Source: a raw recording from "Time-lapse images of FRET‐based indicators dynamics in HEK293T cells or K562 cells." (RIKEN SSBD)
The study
Clustered protocadherins are adhesion proteins involved in neuronal self-recognition. The authors put a FRET donor or acceptor in the protocadherin ectodomain, mix separately transfected cells and test binding between cells by acceptor photobleaching. The collection compares original with optimized linkers, and matched with mismatched pairs.

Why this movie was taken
It is one of several recordings of the matched γB2 pair with original linkers. Live HEK293T cells were imaged 24 h after mixing, on a confocal (60x, one plane). One population expresses mouse γB2 with mTurquoise2 in EC1, the other γB2 with Venus in EC5; both lack the intracellular domain. Top, cyan: donor (405 nm excitation). Bottom, yellow: acceptor, excited directly at 515 nm, so not a FRET channel. Both panels show the same 27.6 x 7.2 µm field. 60 frames, about 1.09 s apart, 0 to 64.2 s. Between frames 10 (10.4 s) and 11 (11.6 s) a 515 nm pulse was aimed at an undrawn 2.8 µm circle, about 88% from the left and 67% from the top of each panel. Lightly smoothed and enlarged; fixed contrast, no drift or fading correction; the brightest donor pixels saturate. Donor brightening in the spot would indicate FRET.

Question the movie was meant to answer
Does donor signal at the contact change when Venus is bleached, and how do both signals behave afterwards?

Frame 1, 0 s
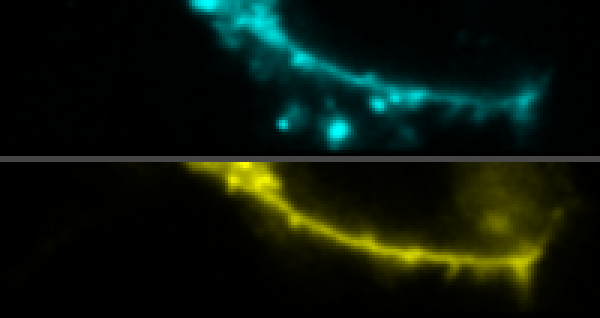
Two HEK293T cells are pressed together, and γB2 from each has gathered along their shared border. mTurquoise2-γB2 from one cell and Venus-γB2 from the other trace the same curved line, which thickens into a brighter cluster at one end and carries short spurs. Enrichment of both proteins here fits trans adhesion holding them at the contact. From structural work, clustered protocadherins bind head to tail through EC1–EC4, so EC1 of one molecule lies near EC4 and EC5 of its partner. That should bring donor and acceptor close enough for FRET.

The donor cell is probably the one on the convex side, where mTurquoise2 also fills bright puncta, likely vesicles in secretory or endocytic traffic. Dim Venus haze and a spot on the concave side suggest the acceptor cell's interior. Without the intracellular domain, γB2 loses its own cytoplasmic signalling and sorting sequences, so the contact should mainly report ectodomain binding.

The pulse will strike the far end of the contact, where the line meets a spur and both labels are present. Overlap at this resolution shows only co-accumulation, not binding. If Venus is quenching mTurquoise2, destroying Venus should brighten the donor there; later Venus recovery would report exchange of γB2.

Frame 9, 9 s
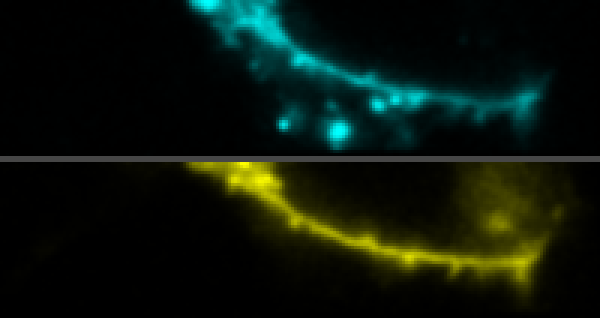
The contact holds steady over these nine seconds: mTurquoise2-γB2 and Venus-γB2 keep the same curved line, dense cluster and spurs, and both labels stay within about 2% along the middle of the border. The two membranes therefore stay in register, as expected of a settled adhesion a day after mixing. A constant pattern does not mean fixed molecules, however, because γB2 could be diffusing or exchanging along the border at equal rates in and out, which only a local bleach can reveal.

The large donor puncta also barely move, so if they are vesicles they are probably docked or confined rather than riding along microtubules. The fainter donor material beside the dense cluster shifts slightly, perhaps from small membrane or vesicle movements.

At the site to be bleached, both labels are still present. mTurquoise2 there drifts down by some 2–3%, mostly at the tip, probably as membrane shifts through the focal plane or the label fades slightly. Any dequenching must therefore show against a gently falling baseline, not a rising one.

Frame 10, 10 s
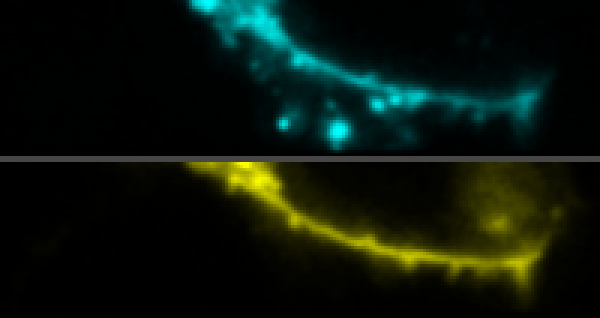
The contact does not visibly change in this last second before the pulse. mTurquoise2-γB2 and Venus-γB2 still share the border and the spur at its far end, and the small differences in brightness there are no larger than the earlier flicker. The donor cell's puncta also hold their places, so neither membrane movement nor vesicle delivery is visibly altering the target.

This frame is therefore the reference for the bleach. If FRET is occurring, the mTurquoise2 signal at the target is already partly quenched, but a single brightness level cannot show that. Any rise would be diluted by donors without a nearby Venus, such as unpaired γB2 or protein just inside the donor cell. A small rise would therefore not by itself mean that few molecules are bound.

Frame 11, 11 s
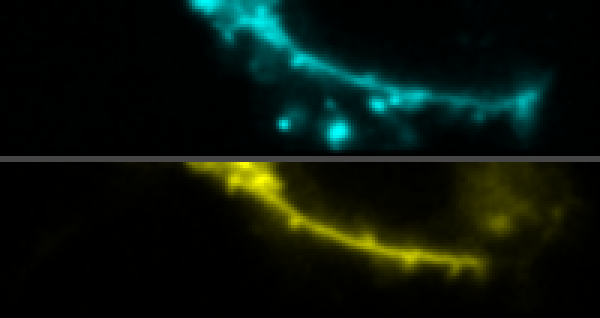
The pulse has destroyed nearly nine tenths of the Venus fluorescence on the acceptor cell's γB2 at the far end of the contact, while the adhesion itself stays in place. The Venus line now stops short and its terminal spur is almost dark, yet mTurquoise2-γB2 still follows the same border and spur. Venus-γB2 is therefore probably still there and bound, but no longer able to accept energy.

The donor at that end brightens by about 20% in this single step, while mTurquoise2 along the rest of the border changes by only 1–2%. The jump is more than ten times the earlier flicker and runs against the slight fall before the pulse. This is what loss of a quenching acceptor predicts, and corresponds to an apparent FRET efficiency of roughly 17% averaged over paired and unpaired donors. Two photochemical effects could add to it: bleached yellow proteins can sometimes turn into a cyan emitter, and yellow light can itself raise the emission of some cyan proteins by 10–15% (PMC3072413).

The Venus edge lies about half a micrometre outside the target and is some 1.2 µm wide. The fringe of the pulse probably explains this, because the acceptor cell's internal spot, also outside the target, dims by about 15% too. The edge alone therefore cannot say how much γB2 mixed during the pulse.

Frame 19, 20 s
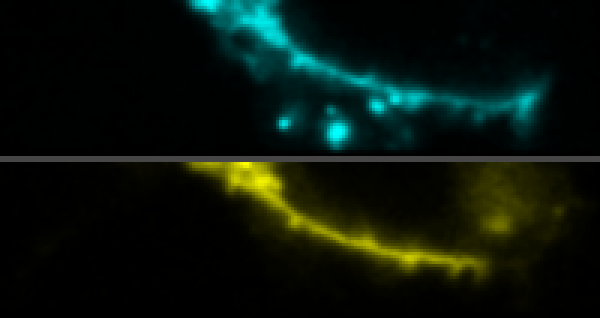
ΓB2 on the acceptor cell barely exchanges along the contact over these nine seconds. The bleached stretch regains only about 3% of its Venus, all within the first few seconds, and the intact Venus still ends at the same place. A freely diffusing membrane protein would typically spread a micrometre or more in this time and blur that edge. Most γB2 here is therefore probably held by trans binding, perhaps reinforced by cis packing into a lattice. A related protocadherin, γB4, also without its intracellular domain, forms ordered zigzag arrays between HEK293 cells (PMC11830823). Trans binding alone need not hold a protein this firmly: LI-cadherin stays mobile within HEK293 contacts (PMC3478510).

mTurquoise2-γB2 keeps outlining the bleached end and its spur at 17–20% above its pre-pulse level, so the adhesion survives. That rules out flicker and fits lasting dequenching, although a Venus photoproduct could also persist.

Beside the dense cluster, the donor cell's faint material opens into a loop around a dark centre, probably a membrane fold or vacuole. A small punctum also sharpens next to the largest one by about 17 s, probably a vesicle entering focus. The large puncta stay put.

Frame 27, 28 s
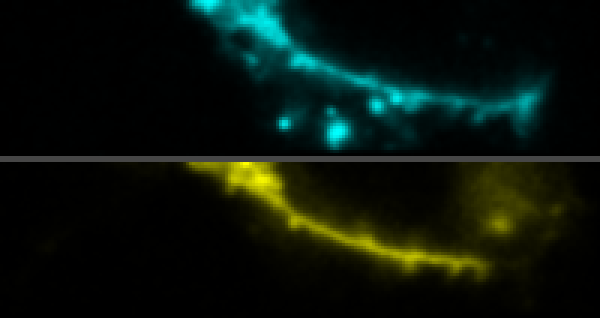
The acceptor cell still has not refilled its bleached contact about 17 s after the pulse. The Venus line ends at almost the same place with a similarly steep edge, and its spur remains nearly dark. Continued lack of exchange strengthens the case that most γB2 here is held in place. Neither lateral diffusion from the intact border nor delivery of fresh Venus-γB2 is visibly replacing it, although a small mobile fraction could go unnoticed.

mTurquoise2-γB2 persists at the bleached end and spur, with only small fluctuations. The donor signal therefore shows no clear further rise or return to baseline, as expected if its acceptors remain dark, but this still does not exclude a Venus photoproduct.

Beside the dense cluster, the donor cell gathers diffuse signal into a small punctum by about 23 s, which then stays. It has no distinct Venus counterpart, so it is probably a donor vesicle or membrane fold entering focus, rather than new adhesion.

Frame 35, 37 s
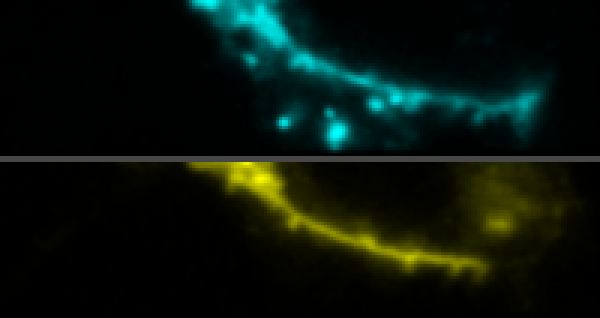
The adhesion remains in place about 26 s after the pulse, and the acceptor cell still does not refill its bleached end. Venus-γB2 stops at the same place along the border, with no visible front creeping toward the dark spur. The longer wait makes slow lateral mixing a weaker explanation and favours γB2 held in a stable trans-bound assembly, though crowding or a membrane barrier could also slow it.

mTurquoise2-γB2 still outlines the bleached end and spur, but its two parts now behave differently. Along the bleached border leading to the tip, the donor keeps its full rise, still about 20% above the pre-pulse level. At the tip itself it has slipped to roughly 10–12% above, while the unbleached border stays level. Renewed quenching would need fluorescent Venus to return, and none has. The tip is therefore more likely losing mTurquoise2-γB2 from the focal plane as the membrane shifts.

In the donor cell, the punctum and loop beside the dense cluster persist and the large puncta stay in place, one keeping a faint tail. These compartments are therefore probably confined, and no delivery to the contact is visible.

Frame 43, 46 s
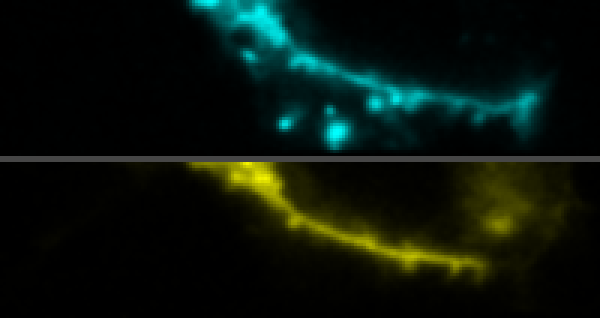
The adhesion stays locked in place, and the acceptor cell still has not replaced bleached Venus-γB2 about 35 s after the pulse. Intact Venus ends at the same short spur, and the stretch beyond it remains dark. Any exchange at this contact is therefore too slow or too small to see over half a minute, consistent with most γB2 being held by trans binding. Without a contact-free membrane for comparison, however, binding cannot be separated from other restraints on mobility.

mTurquoise2-γB2 continues to mark the bleached end, with no clear step up or down. A retained donor signal beside dark acceptors still fits dequenching, but adds no new proof of FRET.

Inside the acceptor cell, the faint Venus haze and strands change shape slightly while the brighter spot stays nearby, probably reflecting small movements of internal membranes. None visibly reaches the bleached border. The donor cell's puncta also remain confined, so neither cell shows delivery to the contact.

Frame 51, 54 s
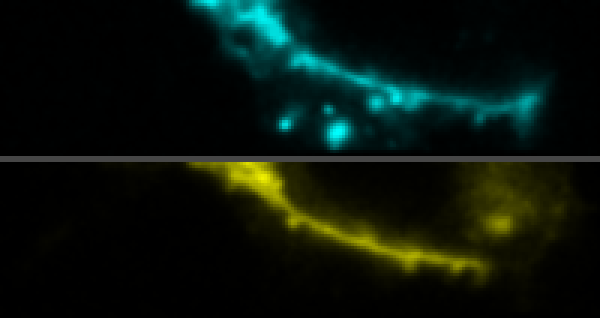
The donor cell's small punctum beside the dense cluster breaks up, while the adhesion itself does not change. The punctum creeps a few tenths of a micrometre toward the loop of donor material, is still bright at 49 s, dims sharply by 50 s and is gone by about 51 s. So it lasted roughly half a minute. As it goes, a fainter spot appears beside it on the loop's rim by about 52–54 s. The punctum therefore probably merged into, or slid along, this membrane fold, with some of it leaving the single focal plane. Fusion with the plasma membrane is possible, but no spreading signal or brightening of the nearby border supports it. The larger puncta stay put, so this was a local rearrangement.

At the contact, Venus-γB2 still ends at the same short spur about 43 s after the pulse. mTurquoise2-γB2 keeps marking the bleached end, still about 20% above its pre-pulse level along the line but less than half that at the tip. Membrane remodelling in the donor cell and shifting Venus haze inside the acceptor cell show that both cells remain active, yet neither visibly renews γB2 at the bleached border.

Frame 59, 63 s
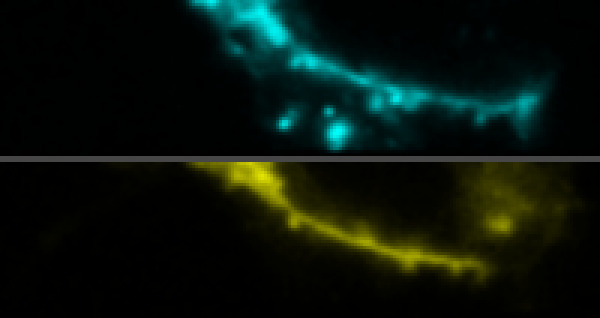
The adhesion holds to the end of this interval, and the acceptor cell still has not visibly replaced its bleached γB2 about 52 s after the pulse. Intact Venus-γB2 ends at the same short spur, its edge unmoved within about 0.15 µm. This fits most acceptor γB2 being held by trans binding, but the donor cell's γB2 was never bleached, so its steady line says nothing about how fast its molecules exchange.

mTurquoise2-γB2 along the bleached line still sits almost 20% above its level before the pulse, as lasting loss of a FRET acceptor would predict. At the tip it is now only about 6% above. Venus there is as dark as before, so the tip has probably lost donor from the focal plane rather than regained quenching. A mismatched pair would be needed to test whether the rise is specific to matched γB2.

In the donor cell, the spot on the loop's lower rim brightens steadily and creeps along it, so material from the lost punctum may be gathering in this fold. The punctum nearest the border has dimmed by about a quarter since 22 s while the larger ones stay put.

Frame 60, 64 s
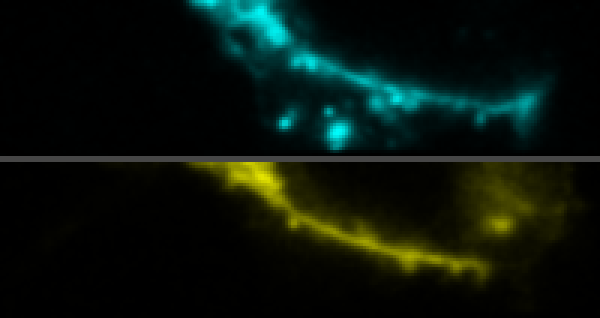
The adhesion does not visibly change in this last second. About 53 s after the pulse, Venus-γB2 still ends at the same short spur, and mTurquoise2-γB2 still follows the border through the bleached end. Small brightness differences there and in the donor cell's puncta are within flicker.

The acceptor cell therefore ends the recording without visibly refilling its bleached contact. The bleached stretch lies at the tip of the labelled border, so intact γB2 could enter along the contact mainly from one side, and the free membrane beyond has little Venus to offer. Poor supply may thus add to trans binding in keeping the tip dark. Slower turnover, over minutes, remains possible, as at many adhesive junctions, but this movie is too short to show it.

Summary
Two HEK293T cells adhere through γB2, whose ectodomains are known to bind head to tail in trans. mTurquoise2-γB2 and Venus-γB2 share the same border, dense cluster and spurs, and this pattern is steady from 0 to 10.4 s. By 11.6 s the pulse has removed about 88% of Venus fluorescence from the acceptor cell's γB2 at the far end, while mTurquoise2-γB2 there brightens by about 20%. The adhesion survives the loss of acceptor fluorescence.

From then until 64 s, intact Venus ends at the same short spur. The bleached stretch regains only about 3% in the first seconds and nothing visible after that, so most acceptor γB2 is not exchanged within 53 s. Trans binding with cis packing could hold it, as in the ordered arrays that γB4 without its intracellular domain forms between HEK293 cells (PMC11830823). Limited supply at the tip or crowding could also contribute. Trans binding alone need not immobilise a protein: LI-cadherin diffuses within HEK293 contacts and recovers fully in minutes (PMC3478510). Meanwhile the cells stay active: a donor punctum appears beside the cluster by about 23 s and breaks up at 50–51 s, apparently into a nearby membrane fold, and Venus strands shift inside the acceptor cell.

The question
Largely answered for this contact. mTurquoise2-γB2 at the bleached end rises by about 20% between 10.4 and 11.6 s, more than ten times the pre-pulse flicker, with no more than 1–2% change along the rest of the border. This fits FRET across the trans pair, with an apparent efficiency near 17%. Afterwards the bleached line keeps almost all of its rise to 64 s. The tip slides from 20% to about 6% above baseline, although Venus stays dark there. That slide is therefore not renewed quenching; it is more likely donor leaving the focal plane, since the tip was already dimming slightly before the pulse. Venus on the unbleached border fades by about 17% from imaging.

Three sister recordings of the same pair show rises of 16–18%, and two with optimized linkers show 21 and 34%. In one sister recording, bleaching Venus inside the acceptor cell, away from the donor, gave no donor-channel gain, which argues against a cyan-emitting Venus photoproduct. Direct photoactivation of cyan proteins by yellow light is another known artefact (PMC3072413). In one optimized-linker recording, donor signal with least Venus rose by only about 7%, so photoactivation could supply part of the rise but probably not all. A donor-only bleach and a mismatched pair are still needed to establish specificity.

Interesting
1. Several spurs carrying both labels point into the donor cell. The one at the bleach edge strengthens after the pulse: mTurquoise2 rises by nearly half by 64 s, and Venus by about a quarter despite fading, so the two membranes change together. It could be an acceptor-cell protrusion gripped by donor membrane, or a fold of the contact entering focus. Moderate confidence; z-stacks or electron microscopy with separate membrane dyes would tell.

2. The donor cell's large puncta lack clear Venus counterparts, which suggests donor-only traffic rather than uptake of bound pairs. Low confidence, because Venus is more acid-sensitive than mTurquoise2 and could be dark in lysosomes. Neutralising compartments with ammonium chloride and labelling Golgi, endosomes and lysosomes would separate these. The punctum nearest the border dims by about a quarter between 22 and 61 s; it may be dispersing or leaving focus.

3. The acceptor cell's internal Venus spot dims by about 15% at the pulse, then brightens steadily by about 30% to 64 s while border Venus fades. It was already brightening before the pulse, so gradual vesicle accumulation or focal movement is likelier than a response to bleaching. Low confidence; a z-series with a Golgi or endosome marker would test this.

